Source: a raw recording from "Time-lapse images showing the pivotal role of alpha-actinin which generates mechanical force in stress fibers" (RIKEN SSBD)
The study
The authors compare mouse C2C12 myoblasts expressing an shRNA against all four isoforms of the actin crosslinker alpha-actinin (a knockdown, not a knockout) with cells expressing a non-targeting shRNA. The collection holds confocal time-lapse of stress fibers, FRAP of GFP-actin, and phase-contrast migration movies on glass or 2.3 kPa polyacrylamide gel.

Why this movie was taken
It is one of several recordings for a single-cell migration assay across the two shRNA conditions and two substrates. This one is alpha-actinin knockdown on fibronectin-coated glass, with cells seeded sparsely and grown overnight. It is a single grey phase-contrast panel (Nikon BioStation IM, 37 C, 5% CO2) with no fluorescence. There are 25 frames, 10 min apart, from 0 to 240 min; 0.441 µm per pixel, field 353 x 265 µm. No stimulus or drug is recorded. Seven focal planes 2 µm apart were taken at each time point; only the sharpest plane overall is shown. Contrast is fixed, so bright halos may clip; drift and background are uncorrected. Whole-field brightness changes and stationary blurred shading are probably instrumental or optical (inferred).

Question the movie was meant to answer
How do sparse alpha-actinin knockdown cells on glass move and change shape over 4 hours, for comparison with control cells and with the soft gel?

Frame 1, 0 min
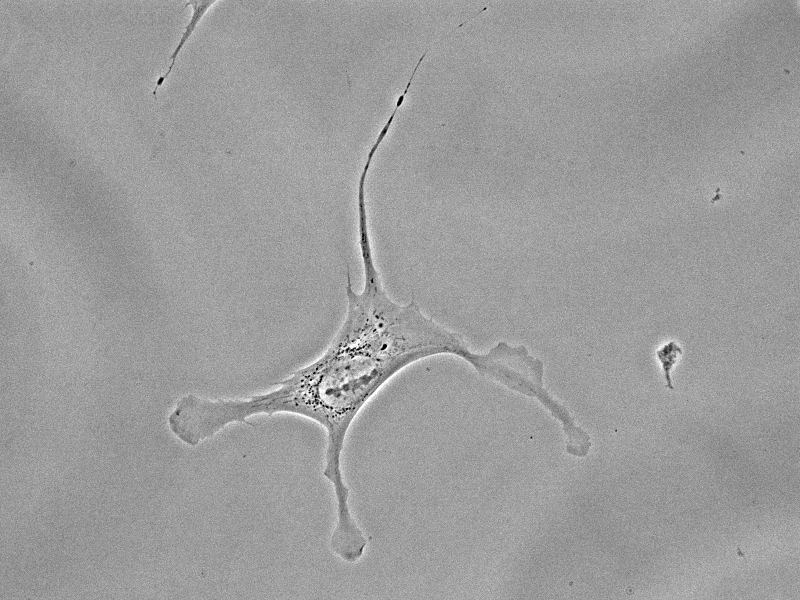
This is a single mouse myoblast crawling on fibronectin, a migratory muscle precursor with no neighbours touching it to guide it. Such cells normally move by pushing out actin-driven lamellipodia, anchoring them through integrin adhesions, and using myosin II in stress fibers to pull the body forward and free the rear. Alpha-actinin crosslinks actin filaments within stress fibers and helps couple them to adhesions. Depleting all four isoforms therefore probes how the cell balances protrusion, traction and detachment on rigid glass, where contractile tension is normally high.

At the start the cell is well spread but has no single front. Three arms end in or carry thin, ruffle-edged fans, probably competing lamellipodia. The fourth is a process over 100 µm long that thins to a beaded thread with detached specks beyond its tip, which suggests a trailing tail that failed to release cleanly. The smooth concave edges between arms imply that the cortex is still under tension between anchored tips, so contractility is probably not abolished, though phase contrast cannot show actin or adhesions. The nucleus is intact with dark nucleoli, and granules and vesicles crowd around it, so this is an interphase cell. The tip of another cell's process enters the field. Whether this branched shape is due to the knockdown needs the control movies.

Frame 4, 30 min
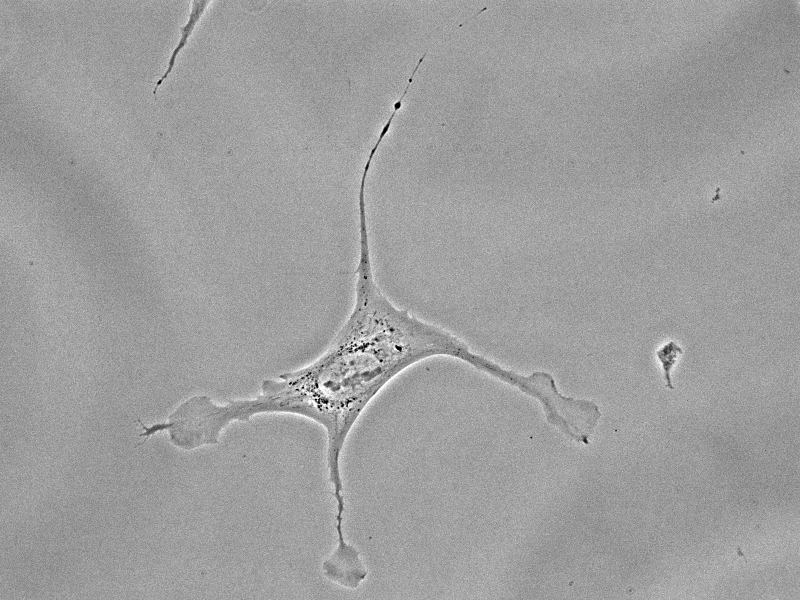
The cell is probing in three directions at once without committing to one, so its arms remodel while the nucleus and body barely move. Protrusion comes in pulses: the broad fan partway along one forward arm at 0 min gives way to a fan at the tip by 10 min, leaving a bare shaft. That fan carries the tip about 14 µm outward by 20 min, then collapses to a dark remnant by 30 min as new sheets spread behind it. A broadening on the shortest arm also moves outward, ending as a terminal fan beyond a thin, beaded neck. These fans probably travel as waves of actin assembly, as in neuronal growth-cone-like waves, though separate fans forming and collapsing could look the same at 10 min sampling.

The opposite arm advances about 16 µm by 20 min, then its tip collapses to a dark, branched stub while a new fan spreads behind it. Probably the tip stayed adhered as its thin sheet withdrew. The long tail stays anchored, and the spikes beside its base are lost, so opposing tethers and the lack of one dominant front probably hold the body in place.

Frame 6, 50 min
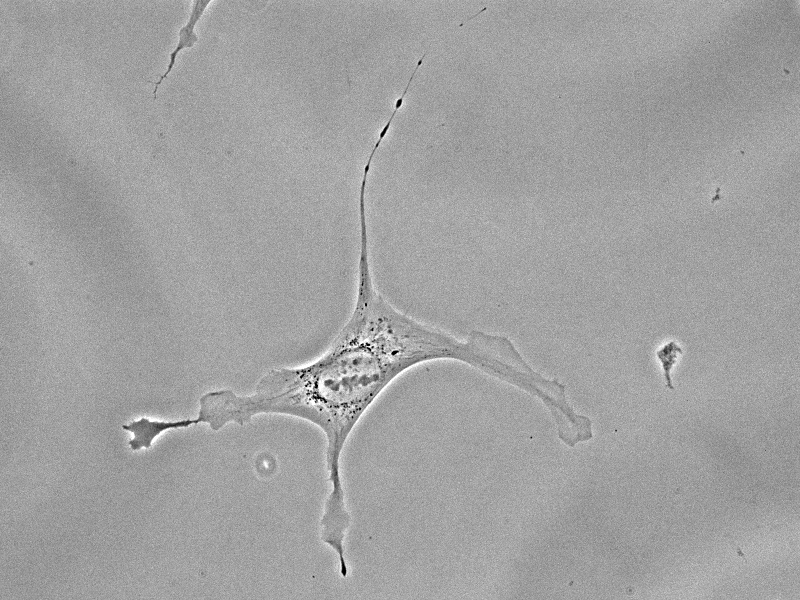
The cell keeps sending pulses of protrusion outward along its arms, and none has yet turned into net movement of the body. The arm that had a fan behind a dark stub now shows a repeat of that cycle. By 40 min the fan had reached and taken over the tip, and by 50 min the tip had collapsed into a dark, thickened pad on a thin stalk, with another fan behind it. The shortest arm is one step out of phase: its end fan collapses by 40 min while a new one appears on the shaft, then enlarges and moves outward. This favours travelling waves, probably of actin assembly, roughly every 20 min in the first arm, though 10 min sampling could hide faster cycles.

The third arm refills its tip as a new sheet swells nearer the body. The arms are not synchronised, so local feedback probably times each one. The neighbour's process also develops a swelling on its shaft. The tail stays anchored.

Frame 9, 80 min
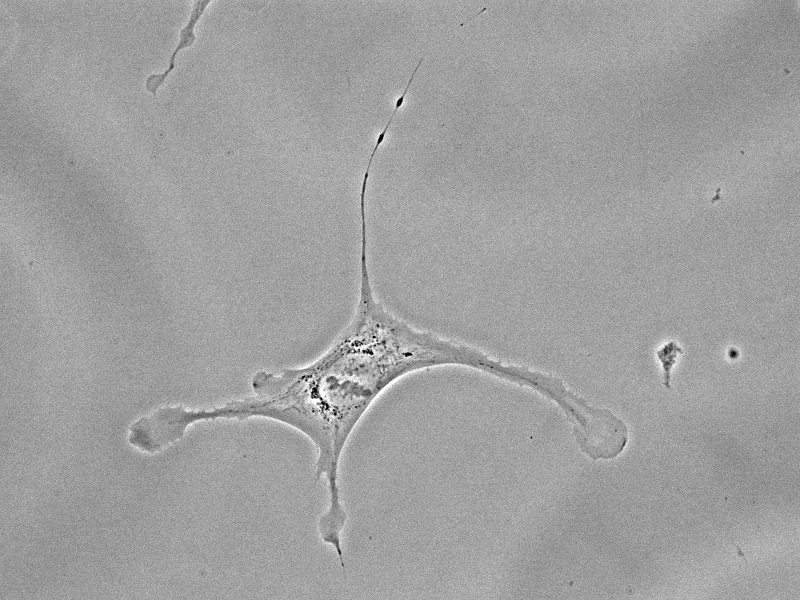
The cell completes another round of outward pulses, but only one arm gains ground. On the forward arm, the sheet on the shaft slides outward and merges with the tip, which becomes a rounded terminal fan about 16 µm farther out. The opposite arm only recovers what it loses: its dark pad shrinks to a compact knob as the tip pulls in about 9 µm by 60 min, then the following fan absorbs it and re-extends. Each wave probably brings fresh actin assembly and adhesion to the tip, with contraction behind it.

The shortest arm restarts with a new shaft fan at 60 min, which nears the tip by 80 min. The forward and opposite tips each wait about 30 min between refills, so the tempo is slower than the 20 min seen earlier.

In the tail, the outermost bead travels bodyward at roughly 0.6 µm/min and the beads become fewer, perhaps by merging. The cell may be draining cytoplasm from the tail, yet its end stays attached. The nucleus scarcely moves, but it has begun to turn: its row of nucleoli swings through roughly 20°, probably under uneven cytoskeletal pull.

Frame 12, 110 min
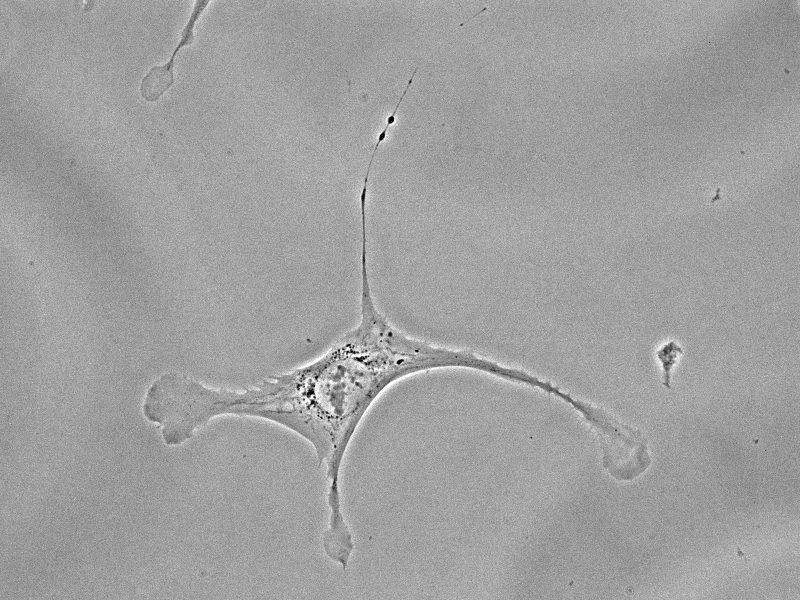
The cell replaces the leading end of its opposite arm in the most complete pulse so far. A new sheet starts at the cell body and spreads along the arm while the old tip contracts into a dark wedge at 90 min, then a thick bead on a thin stalk at 100 min. Local loss of adhesion under myosin tension probably rounds it up. By 110 min the fan has advanced past the bead's position, probably absorbing it, but the tip ends about 7 µm short of where it began.

The forward arm again gains roughly 14 µm, drawing its shaft into a narrow neck, whereas the shortest arm extends and then retracts for no net gain.

The nucleus, displaced by less than 5 µm, turns about 65° in the same sense as before, carrying its row of nucleoli from nearly horizontal to nearly vertical. The nuclear pattern turns largely as a unit, which favours rotation over rearrangement of nucleoli. In isolated epithelial cells, actomyosin drives such turning [PMC12387757]; the cause here is unknown.

The tail's beads do not share one flow. The outermost first moves outward about 3 µm, then bodyward about 12 µm; the middle one holds its place, and the innermost swelling gathers bodyward. The visible end shortens by about 5 µm, so its anchorage may be starting to slip.

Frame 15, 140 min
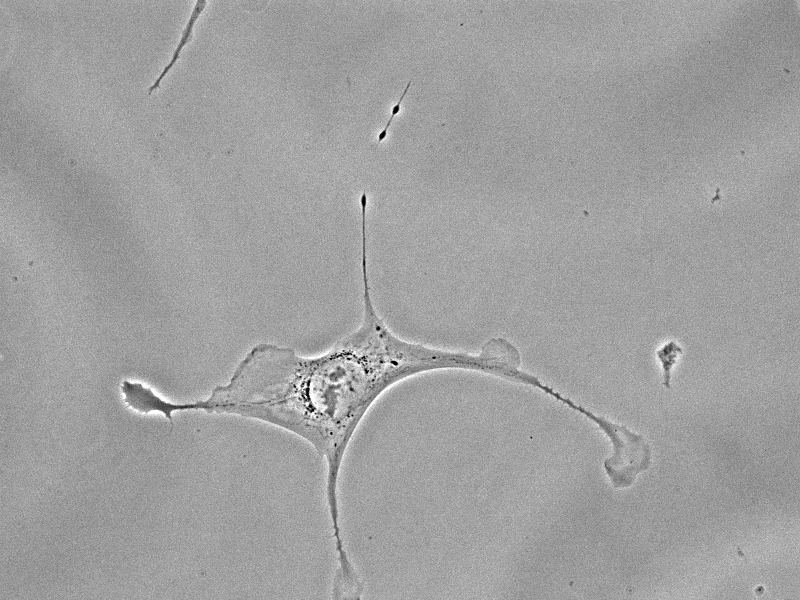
The cell loses the outer part of its tail by breaking it while the end is still partly anchored. The end creeps inward another 6 µm or so by 130 min, so it slips, but the thread between the innermost bead and the next one out parts by then. This leaves a detached piece about 30 µm long, carrying two beads, still stuck to the fibronectin. The stump recoils only about 2 µm, so it is probably held by an adhesion nearer the body, or the thread carried little tension. Steady drainage toward the body is doubtful, because the outermost bead moves outward about 16 µm until 130 min, then back within the severed piece, where membrane tension or local contraction could drive it.

The nucleus stays put, so losing this tether has not freed the body. The opposite arm gains about 14 µm before its tip contracts into a dark pad, while a sheet that emerged beside the body by 130 min spreads broadly. The shortest arm extends out of view, at least 14 µm. The forward arm stalls, although new protrusion starts on its shaft.

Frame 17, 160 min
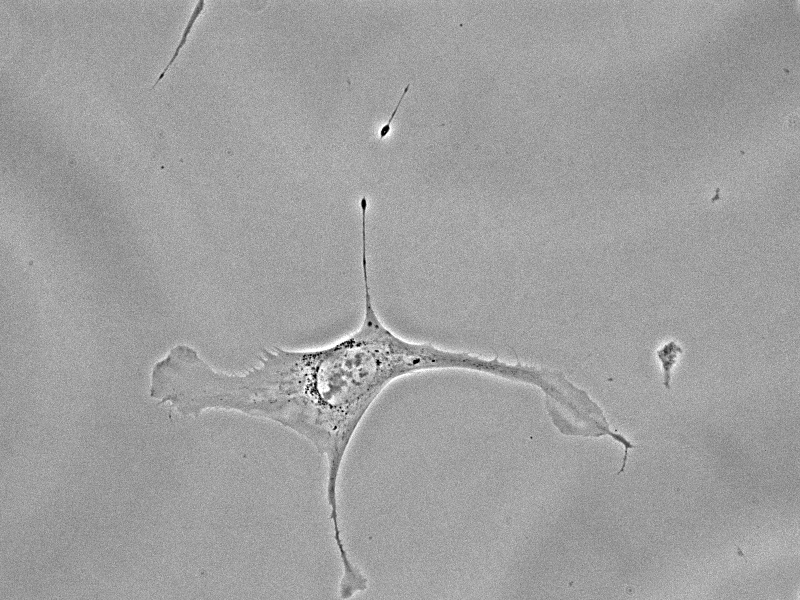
The cell now moves its protrusive sheets out along all three arms, and each old tip collapses ahead of the arriving sheet. On the opposite arm, the dark pad rounds into a dense ball and pulls in about 11 µm by 150 min. The advancing sheet has apparently absorbed it by 160 min, and the arm is now a broad lamella instead of a stalk. Behind it, the retreating edge leaves comb-like spikes, probably retraction fibres held by lingering adhesions.

On the forward arm, the shaft fan slides outward, fastest after 150 min, as the terminal fan shrinks to a thin branched stub that the new fan has not yet reached. That continuity favours travelling waves. The shortest arm pulls back into view before its shaft fan refills the tip.

The nucleus shifts about 5 µm, away from the opposite arm and toward the tail's base, and turns roughly another 25° in its established sense, so the turning outlasts any one pulse. The tail no longer reaches its outer anchorage, so a pull through that thread cannot explain the shift. The severed tail's two beads become one, probably by merging under membrane tension, which needs no connection to the body.

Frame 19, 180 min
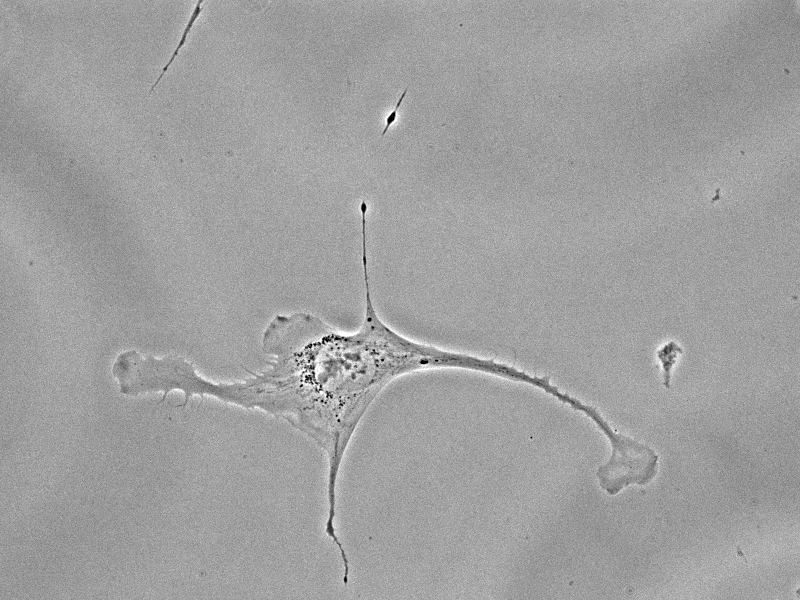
The cell has opened a fourth protrusive site beside the nucleus while two of its arms complete a pulse and gain ground. A small ruffling bud appears at 170 min on the body edge, where the comb of spikes had been, and becomes a lamella about 25 µm wide by 180 min. Its rapid spread suggests a local burst of actin assembly, probably aided by adhesions still at that edge. It may be the next wave for the opposite arm.

That arm's tip advances about 17 µm and then narrows, leaving retraction fibres along its flank. The forward arm's sheet absorbs the branched stub and gains roughly 12 µm, drawing its shaft into a stalk. On the shortest arm, a shaft fan collapses where it formed, so not every sheet travels outward.

The nucleus keeps drifting toward the tail's base, by about 4 µm, and comes to lie just behind the edge where the new lamella opens. In the severed tail, the bead moves about 6 µm away from the cell, confirming motion independent of the body.

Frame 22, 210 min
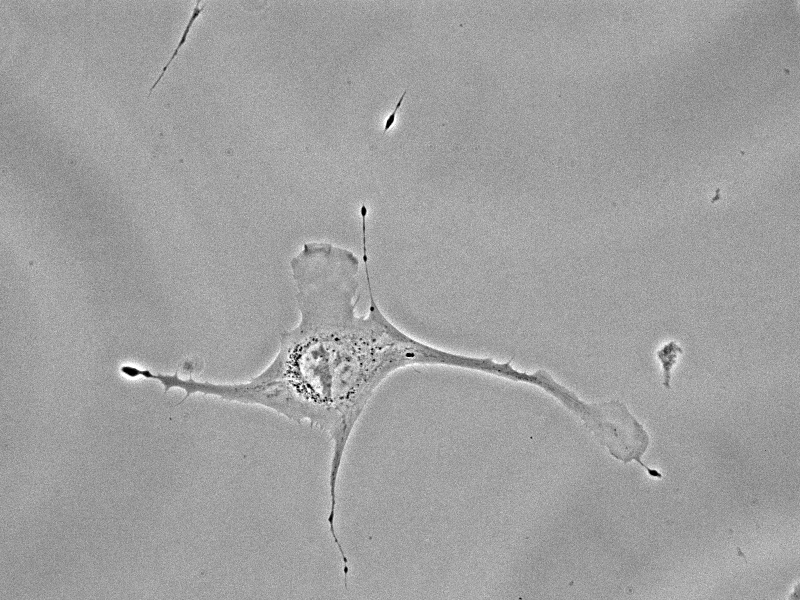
The cell turns the small ruffling site beside its nucleus into a fourth arm while the opposite and shortest arms stop making fans. The lamella advances at about 1 µm/min on average, gaining about 30 µm alongside the tail, with a thickened, ruffled front that probably reflects sustained actin assembly. It does not move down the opposite arm, so my suggestion that it was that arm's next wave was wrong.

The opposite arm's fan shrinks by 200 min, then rounds into a dense club that pulls back about 7 µm. No new sheet follows, perhaps because the sites compete: in neutrophils, membrane tension raised by one protrusion restrains others [PMC4900667]. The forward arm nevertheless keeps cycling, so any such competition is incomplete. Its tip extends to 190 min, while a shaft swelling becomes a fan that moves outward and the stranded tip condenses into a bead and retracts.

The nucleus first moves about 5 µm toward the base of the new lamella by 190 min, then swings back and several micrometres toward the opposite arm, mostly after 200 min. It does not follow the lamella further. Its nucleoli come to lie nearly vertical, which probably reverses part of the earlier turn.

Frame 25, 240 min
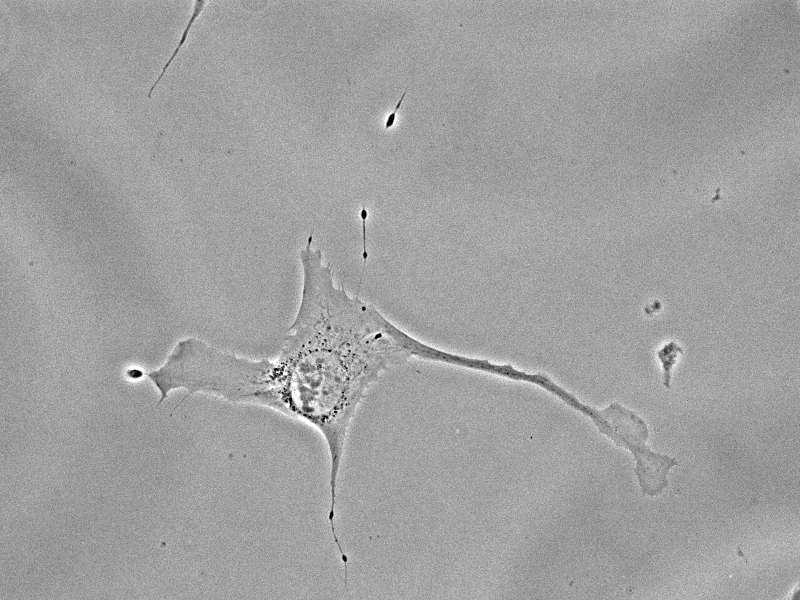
The cell swaps active arms: its fourth arm fails to hold while the opposite arm restarts. The fourth arm gains about 20 µm by 230 min, but its sheet narrows from 220 min and its tip is a dark fork by 230 min. It then pulls back roughly 17 µm, leaving comb-like fibres along its flank, probably where contraction outpaces actin assembly. By 230 min a new sheet has emerged from the body into the opposite arm, and it advances about 25 µm in the next 10 min, almost to the stranded tip ball. This alternation is consistent with competition between sites. Dark threads, probably mitochondria, reach the fourth arm's base.

The forward arm's fan absorbs its bead and gains some 10 µm before a second fan forms behind it. The shortest arm stays fanless. The tail stump's link to the body thins to a fibre, leaving its beads almost in place.

The nucleus shifts about 9 µm, mostly after 230 min, into the angle between the restarting opposite arm and the fanless one, away from the failing fourth arm. Over 4 hours, this cell protrudes vigorously without sustaining one front; whether the knockdown explains that needs comparison with control cells.

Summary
The cell pushes out thin lamellipodia, probably driven by actin assembly, at several sites while contraction pulls unsupported tips back. With no site dominating, much of its protrusion remodels arms rather than carrying the body. Throughout, sheets repeatedly arise on arm shafts or beside the body. Many travel outward and replace tips that have collapsed into dark pads or beads. Refills come roughly every 20 to 30 min at first and stretch to 40 to 50 min later. The forward arm gains most, its tip ending about 40 µm beyond its start. The tail's end slips several micrometres, then its thread breaks by 130 min, leaving a stranded fragment; the body does not spring forward, so this tether was not its main restraint. A fourth arm begins beside the nucleus at 170 min, advances until about 230 min, then retracts as the opposite arm restarts and the shortest arm stays fanless. This suggests that sites compete for shared components or tension, although the forward arm cycles throughout. The nucleus wanders rather than migrates: it drifts about 13 µm toward the tail's base from 140 to 190 min, then swings back toward the opposite and shortest arms.

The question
Partly answered. This knockdown cell protrudes vigorously but migrates little: its nucleus ends only about 15 µm from its start, roughly 4 µm/h net. It stays multipolar, changing from three arms plus a long tail (0 min), through alternating fans and collapsed tips (50 and 140 min), to a four-armed form (180 min) whose fourth arm has begun retracting by 240 min. Concave edges and retracting tips suggest that contractility persists, in keeping with reports that alpha-actinin depletion lowers traction without lowering myosin activity in stress fibers [PMC11347286]. In matched movies on glass, three control nuclei ended roughly 25, 25 and 85 µm from their starts and two other knockdown nuclei about 32 to 35 µm. Two of those control cells were spindle-shaped and one broadly spread, but so few cells cannot separate alpha-actinin loss from ordinary variation, and no soft-gel movie was compared.

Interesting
1. Sheets travel along arms and refill collapsed tips, resembling growth-cone-like waves in hippocampal neurons, where the old tip retracts to meet each wave and myosin II is needed for that retraction [PMC5741660]. I am fairly sure of the outward movement, since intermediate positions recur, but not of the mechanism. A control cell shows similar fans and collapsing tips, so the knockdown is not required. Faster imaging of LifeAct and paxillin, with Arp2/3 or myosin inhibition, would test it.

2. Beads move in both directions and apparently merge on the tail, and movement continues after the outer piece is severed. This could be membrane-tension-driven pearling, independent of the body. I am confident of motion after severing, less of its cause. A control cell also forms beaded threads and leaves a bead behind. A membrane-tension probe, osmotic shifts, actin imaging and laser cutting would separate tension from local contraction.

3. The nucleus turns in one sense through roughly 140 to 150° by 180 min, fastest between 80 and 110 min, then probably turns partly back. In isolated epithelial cells, myosin II drives such rotation [PMC12387757]. I am fairly sure of the turn to 180 min, because the nuclear pattern moves largely as a unit, but less sure of the reversal. A control nucleus also turns, by some 70°, so rotation does not depend on the knockdown. Three-dimensional tracking of labelled chromatin, with dynein or myosin inhibition, would test the cause.

